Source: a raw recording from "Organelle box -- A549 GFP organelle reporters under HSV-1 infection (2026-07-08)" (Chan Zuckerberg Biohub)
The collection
Live A549 human lung adenocarcinoma cells, each well carrying one GFP organelle marker (SEC61B, TOMM20, TOMM70, PEX3 or ATP1B3), are filmed uninfected or with mCherry-tagged herpes simplex virus 1 (HSV-1) at MOI 3. For ATP1B3 there are 21 infected fields (wells B5, C5) and 14 uninfected control fields (A5, D5).

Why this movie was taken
It is one infected ATP1B3 field among many, not chosen for what it shows. Top left: GFP-ATP1B3, a plasma membrane marker, as a maximum projection that may not span the cells' whole depth. Top right: label-free phase reconstructed from brightfield. Bottom left: viral mCherry, which fills infected cells. Bottom right: Hoechst (DNA). The last three are single planes. Spinning-disk confocal; 7 frames, at 0, 3, 6, 9, 12, 15 and 18 h after virus was added; 0.351 µm per pixel. Fluorescence is reduced in size and shown at gamma 0.7 with fixed contrast, so the brightest parts can saturate. Bleaching, drift and focus are not corrected. Cells can move, divide or detach unseen between frames, and fields of one well may overlap and are not independent replicates.

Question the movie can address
What happens, if anything, to the ATP1B3 signal, cell shape, nuclei and viral mCherry over 18 h after virus addition, and how does it compare with uninfected fields?

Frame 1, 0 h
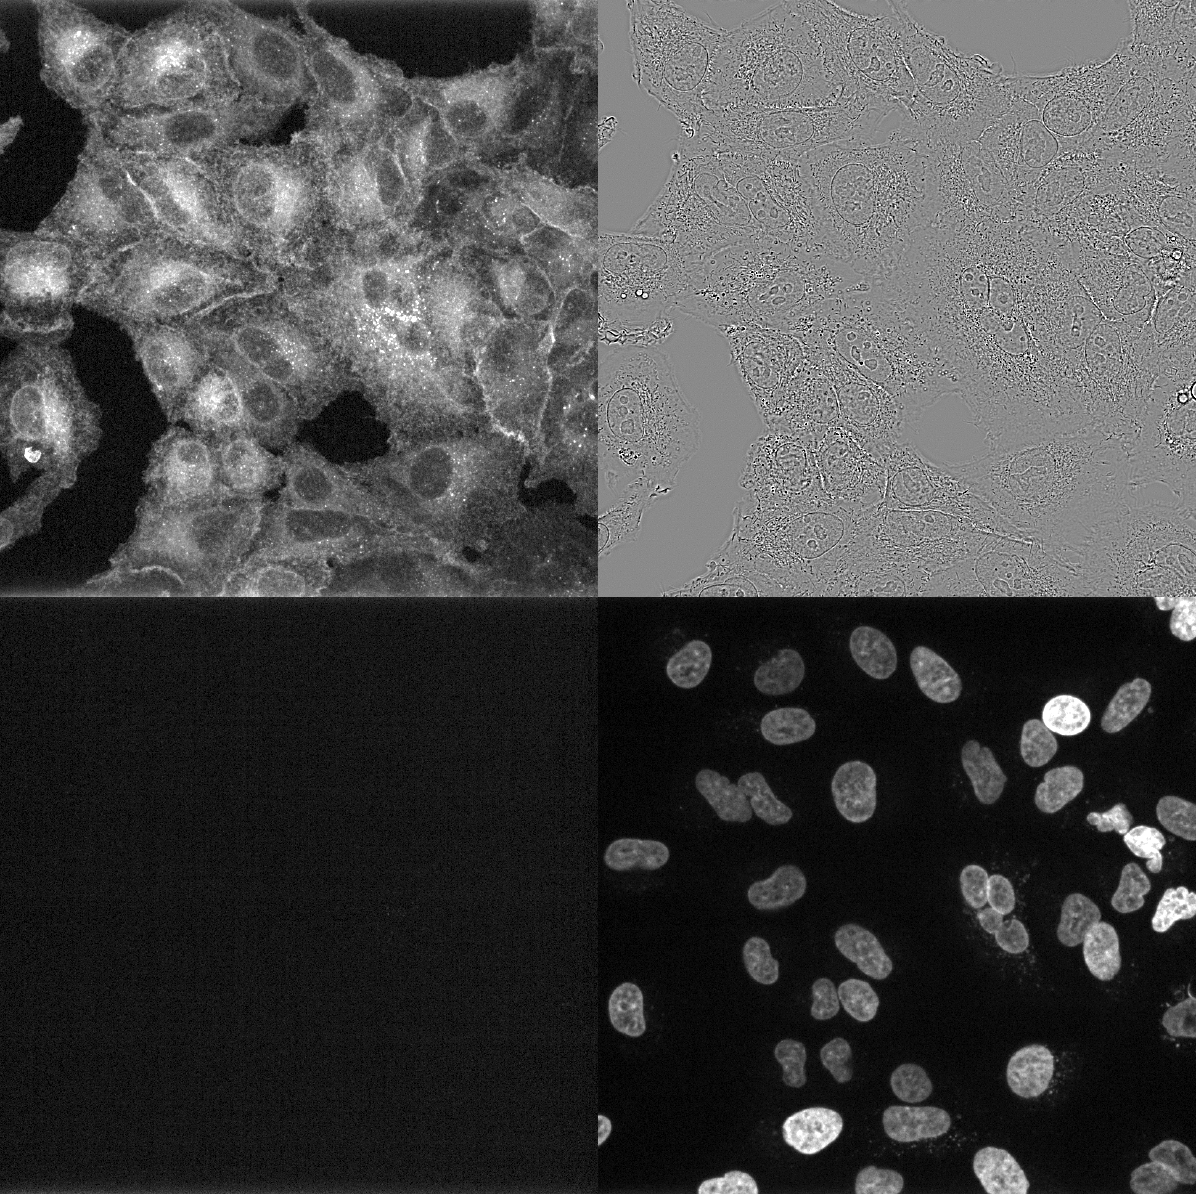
These A549 cells, a lung epithelial cancer line, form a spread, partly confluent sheet, and the virus has just been added. GFP marks ATP1B3, a β subunit of the Na⁺/K⁺-ATPase; β subunits help the catalytic α subunit fold, leave the ER and reach the plasma membrane, where the pump maintains the ion gradients that set cell volume and membrane potential. The marker outlines some cell contacts and ruffled free edges, but also fills a perinuclear zone with puncta and rims several nuclei. That inner pool is probably ATP1B3 in ER, Golgi and endosomes, although the projection also stacks upper and lower membrane over the thick cell centre.

In other work, HSV-1 enters by membrane fusion, delivers its DNA to the nucleus, builds replication compartments there, and remodels chromatin, cytoskeleton and secretory membranes. The experiment asks whether the pump marker and cell shape change along with this.

No cell yet shows viral mCherry, as expected before viral gene expression. Most nuclei are smooth ovals with textured DNA, and nucleoli are distinct in phase. The sheet already varies: one cell holds a cluster of nuclei or lobes, and a few nuclei are bright and irregular, so such features cannot later be credited to infection by default.

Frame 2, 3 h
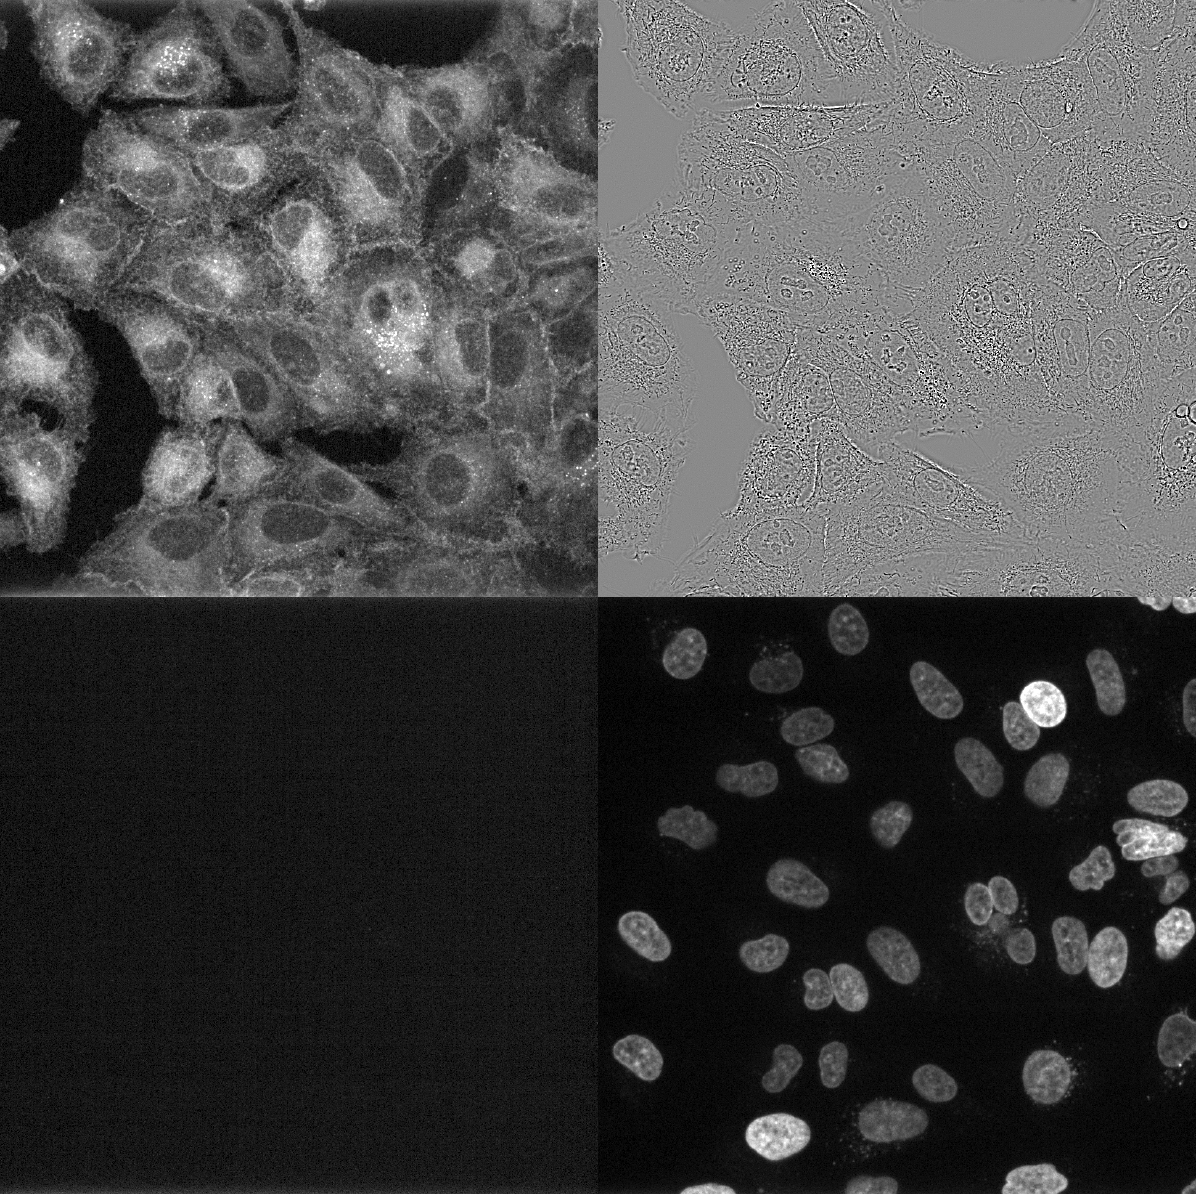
The cells are still moving and rearranging as a healthy sheet does, with no reporter evidence of infection yet. Neighbours have spread into the small gap inside the sheet, narrowing it to a slit, while contacts have parted near the upper free edge. Uninfected fields also close their gaps over these hours.

Viral mCherry remains undetectable. In other HSV-1 infections, entry and the first viral transcription are often under way by 3 h, so this probably reflects the time needed to express and mature enough reporter, rather than absence of virus. Most nuclei keep smooth outlines, textured DNA and distinct nucleoli, so no large replication compartments are apparent.

ATP1B3 stands out as a compact mass on one side of the nucleus in several cells, and the multinucleate cell's puncta have gathered beside its nuclei. This is probably secretory or endosomal membrane around the Golgi region. Uninfected cells carry similar one-sided masses at this time, and such bright pools occupy no larger a share of this sheet than at 0 h, so they give no sign of a viral effect. Contacts and edges still carry the marker, and its overall dimming of about a tenth is close to that in uninfected fields, so the pump has not plainly left the surface.

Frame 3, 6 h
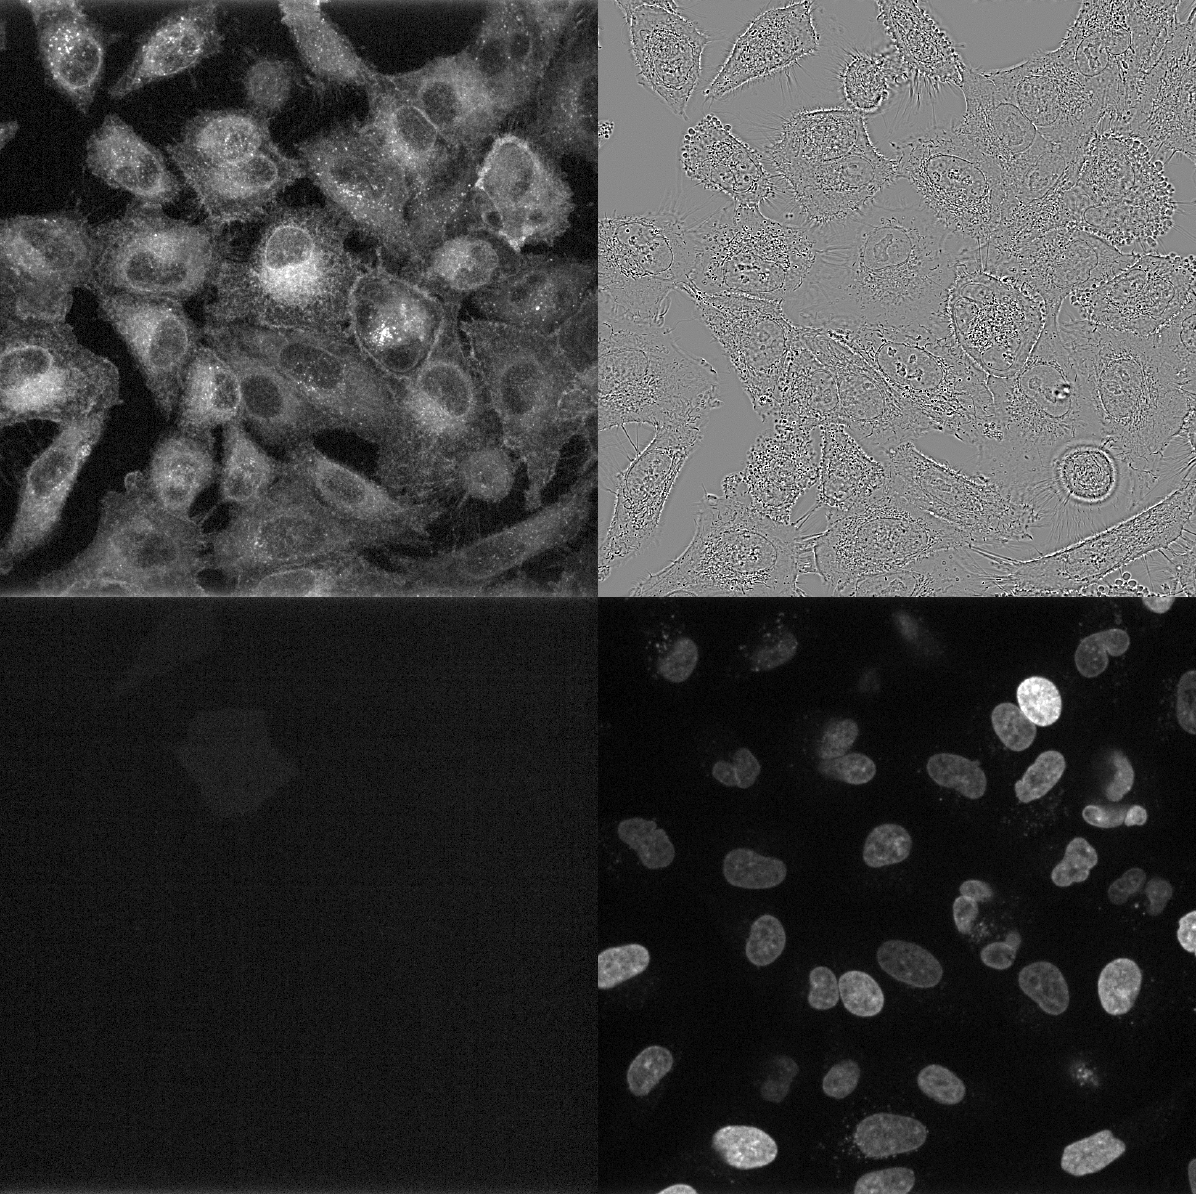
Viral gene expression has become detectable: mCherry faintly fills a patch around two adjacent nuclei near the upper free edge, and more weakly a spindle-shaped cell nearby. The patch could be two overlapping cells or one binucleate cell, so fusion cannot be inferred.

The sheet is loosening more widely than the reporter shows. Cells have pulled in their margins, opening gaps spanned by fine retraction fibres; two have rounded up, and two more, one toward the right and one at the upper-left edge, bleb along their margins. Uninfected fields imaged on the same schedule stay spread and keep closing their gaps, so imaging alone is a poor explanation. Reporter-negative cells are probably infected below detection or responding to the inoculum or to infected neighbours; in other HSV-1 infections, cytoskeletal and adhesion changes drive such retraction. The fully rounded lower cell shows only weak speckled Hoechst rather than the compact, very bright chromosomes of mitotic cells in uninfected fields, so detachment with the nucleus lifted out of the plane fits better than a clear metaphase.

ATP1B3 sharply rims the contracted multinucleate cell and the right-hand blebbing cell, probably because membrane stands more upright or folds there, so surface pump persists. Its overall signal has nevertheless fallen to about two-thirds of the start, against at least 87% in uninfected fields. Most nuclei stay oval and textured, without clear replication compartments.

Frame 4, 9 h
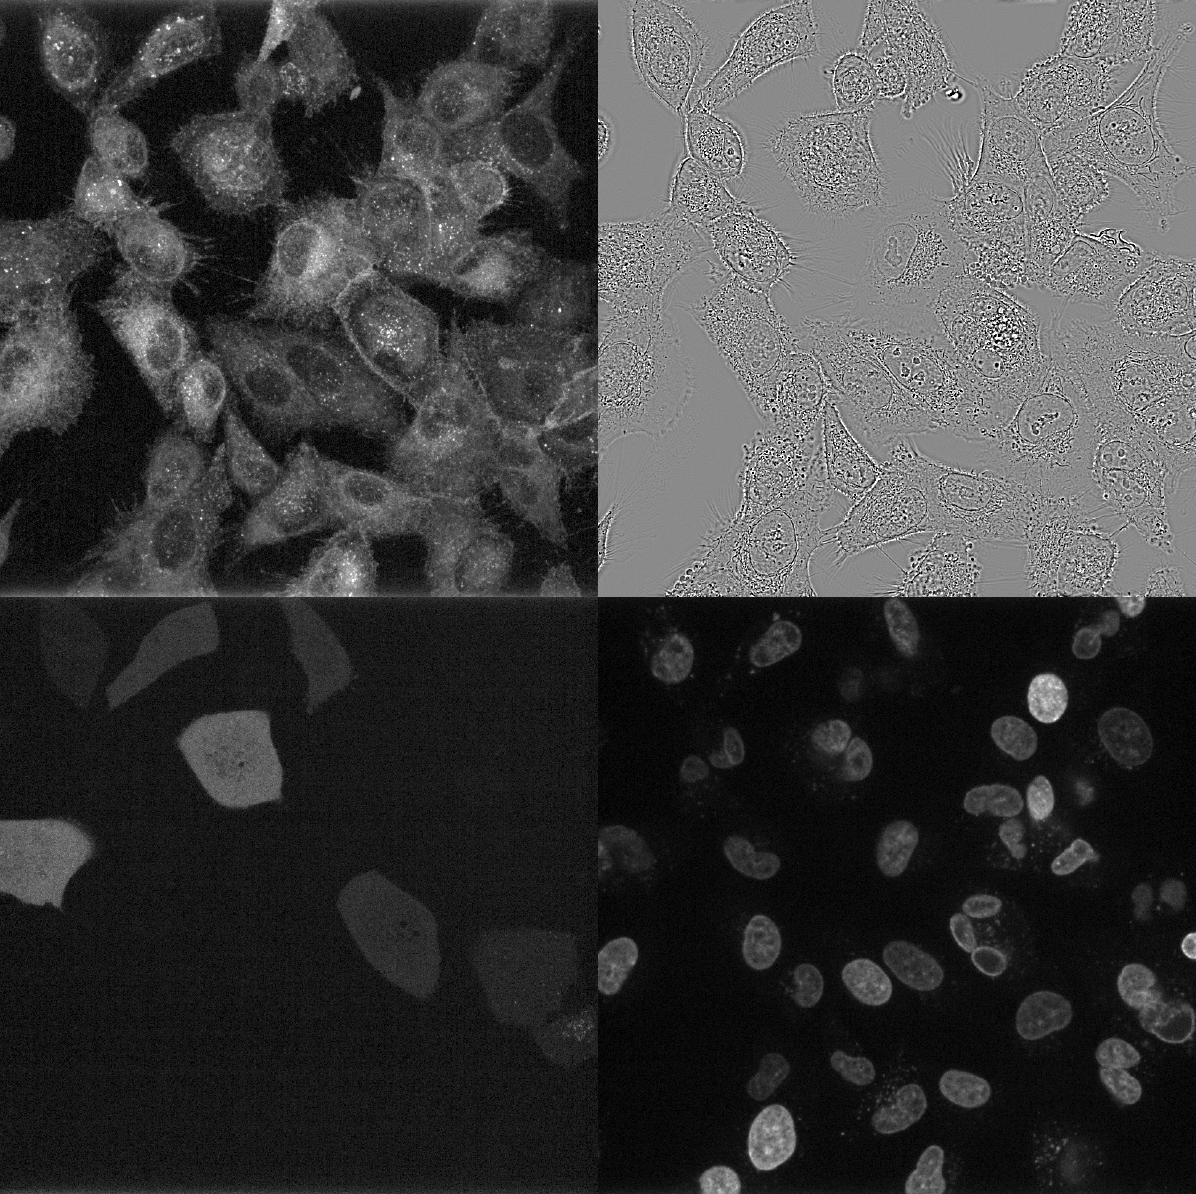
Viral gene expression is spreading through the field and rising within cells, but unevenly. The 6 h pair of nuclei now lies in a bright mCherry patch with one sharp outline, favouring a single binucleate cell; the left-edge cell is similarly bright, and about six others are dimmer. At MOI 3 this probably reflects different viral doses and start times; onset differed by more than 3 h between cells even at MOI 5 in other work (PMC5671993).

One mCherry-positive nucleus at the right edge now has a Hoechst-bright rim and paler interior, and a few others hint at it. Expanding replication compartments push chromatin outward like this in other HSV-1 infections (PMC6832731), though focus contributes. The multinucleate cell has also turned positive, but its nuclei had bright rims before any mCherry and these are no stronger now, so they are not yet evidence of replication. One mCherry-positive right-edge cell already contains bright reporter puncta.

The sheet has parted further, leaving retraction fibres, while uninfected fields have become more confluent. Many retracted cells lack mCherry, so shape does not simply track the reporter. The rounded lower-right cell is gone, and a spread cell with paired nuclei lies nearby; division is possible but was not seen.

ATP1B3 still edges the multinucleate cell, whose inner puncta are more scattered. In the binucleate cell, distinct nuclear rims have given way to a wrinkled texture, perhaps folded membrane over a slightly contracted cell.

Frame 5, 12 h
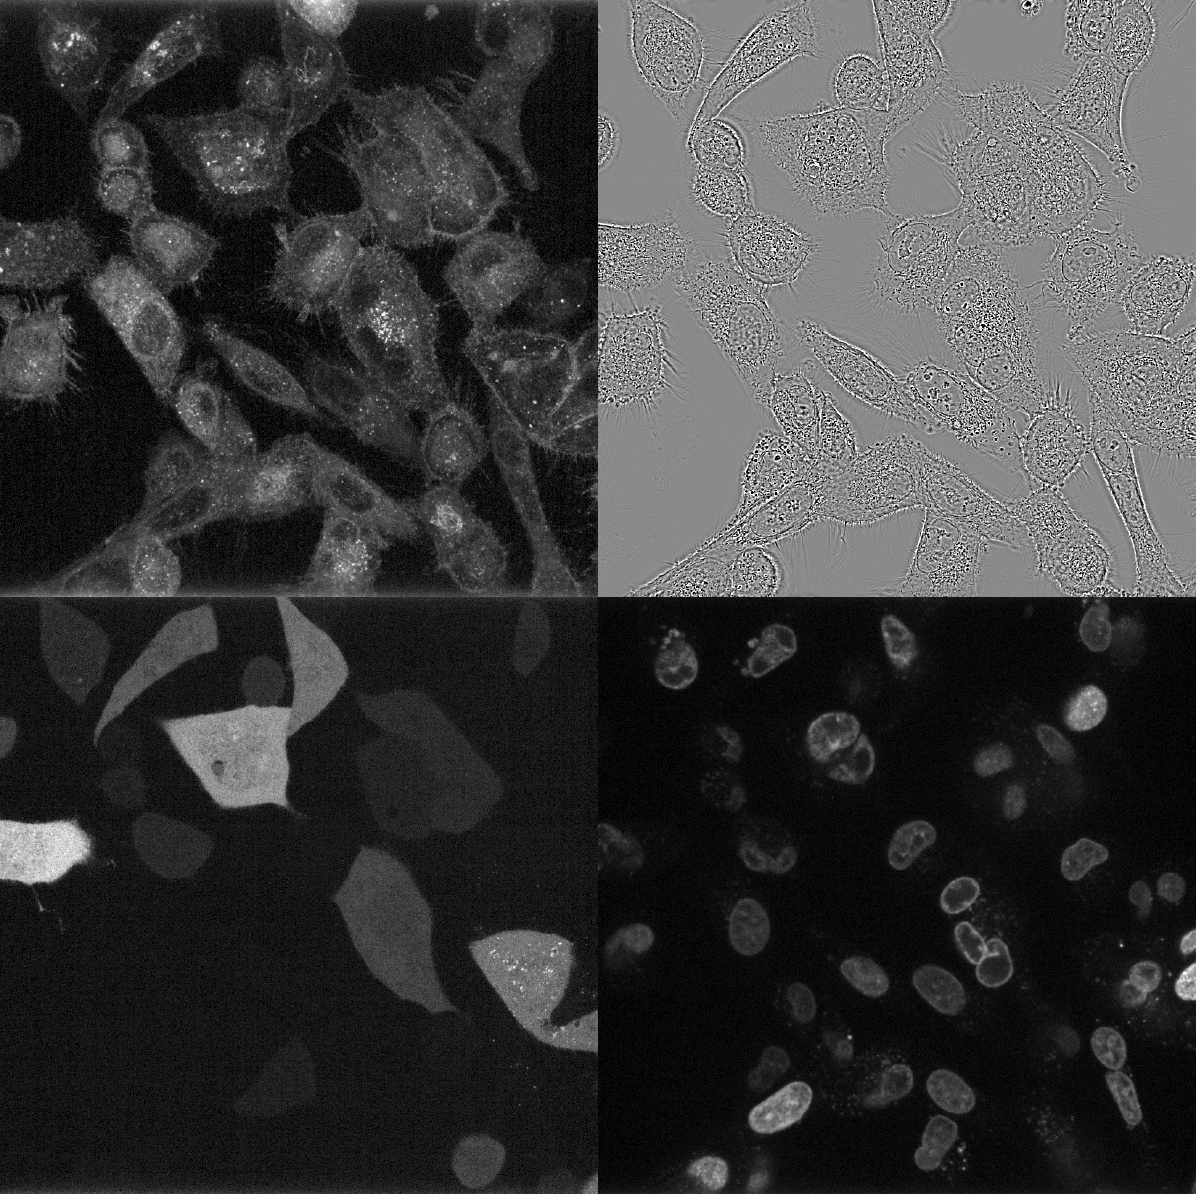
Infection is advancing in two ways: viral protein keeps accumulating in the early cells, and new cells cross the detection threshold. mCherry now marks roughly 38% of the cell-covered area, up from 18% at 9 h. It is brighter in the binucleate, left-edge and multinucleate cells, has jumped about tenfold in the right-edge cell, which also fills with bright reporter puncta, and is newly faint in the left-hand chain, a rounded cell near the top, two lower cells and a broad patch in the upper-right cluster. ATP1B3 still draws a boundary inside that patch, so neighbouring cells expressing similarly fit better than fusion.

The multinucleate cell's nuclei have emptied into sharp Hoechst rings around pale centres, much stronger than the rims they began with. The binucleate cell's nuclei have swollen, with DNA pushed into rims and strands, and two upper-left infected nuclei look similar. Expanding replication compartments are the likely cause, and nuclei also enlarge by 12 h in infected Vero cells (PMC6832731), though mCherry does not mark the compartments directly.

ATP1B3 gathers into coarser puncta and short threads over the binucleate cell's centre and in the upper-left cells, probably Golgi or endosomal membrane being reorganised. Around the multinucleate cell its rim is weaker, through surface loss or flattening; uninfected fields dim far less, so bleaching explains little.

Reporter-negative cells below have also narrowed into spindles while keeping mostly oval, textured nuclei. Uninfected cells do not, so virus exposure is implicated even where expression is not detected.

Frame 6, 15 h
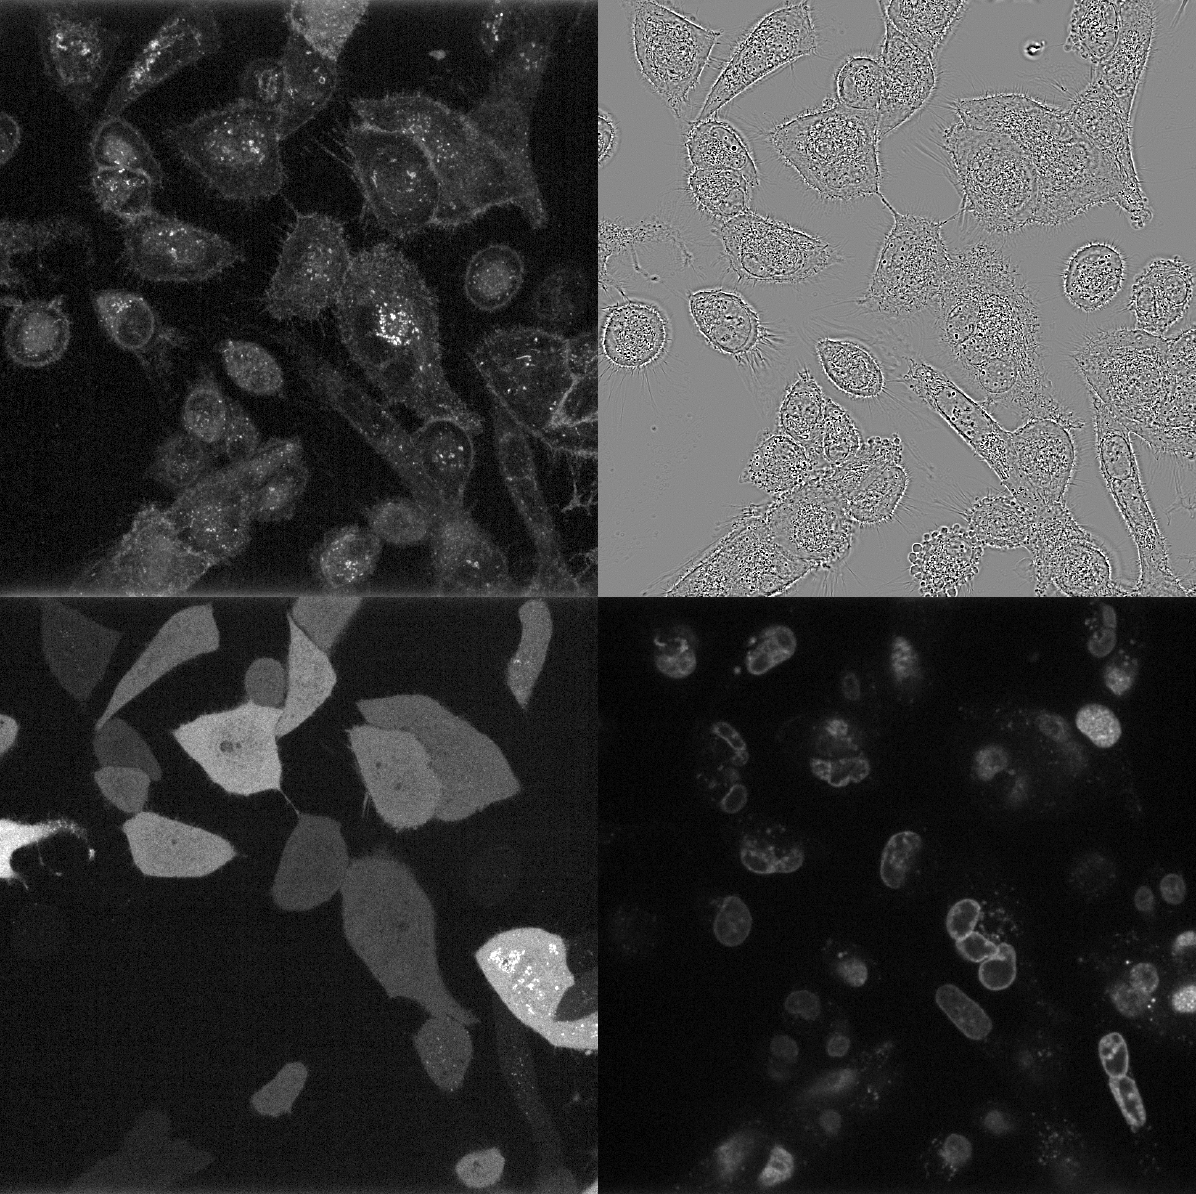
Infection is now progressing on staggered schedules. mCherry has risen sharply in the left-hand chain and the upper-right cluster, while the binucleate and multinucleate cells have nearly levelled off. The upper-right patch resolves into two cells with different mCherry levels across a sharp ATP1B3-marked border, confirming separate neighbours. A thin strand joins the binucleate cell to a newly positive neighbour, but their unequal mCherry suggests a tether rather than free cytoplasmic exchange.

Chain nuclei now show Hoechst rims around pale interiors, and so do paired nuclei in the right-hand spindle, where mCherry is just appearing. This strengthens the link between chromatin displacement and infection, probably through replication compartments.

ATP1B3 is concentrated in coarser puncta in several positive cells, especially the multinucleate one, while contacts and edges keep some marker. Its diffuse signal has dropped about as much in reporter-negative as in reporter-positive cells, to about a third of the start around nuclei, whereas uninfected fields keep more than two-thirds. Reduced supply under viral host shutoff, which cuts host gene expression broadly (PMC7235440), or internalisation and degradation could cause this; dimmer surroundings also make puncta stand out.

The bright left-edge cell has collapsed into a ragged remnant, probably dying. Several cells with little or no mCherry have also rounded, and one lower cell blebs heavily, so rounding and blebbing do not follow reporter level. Uninfected cells seen rounded at these times are mostly in mitosis.

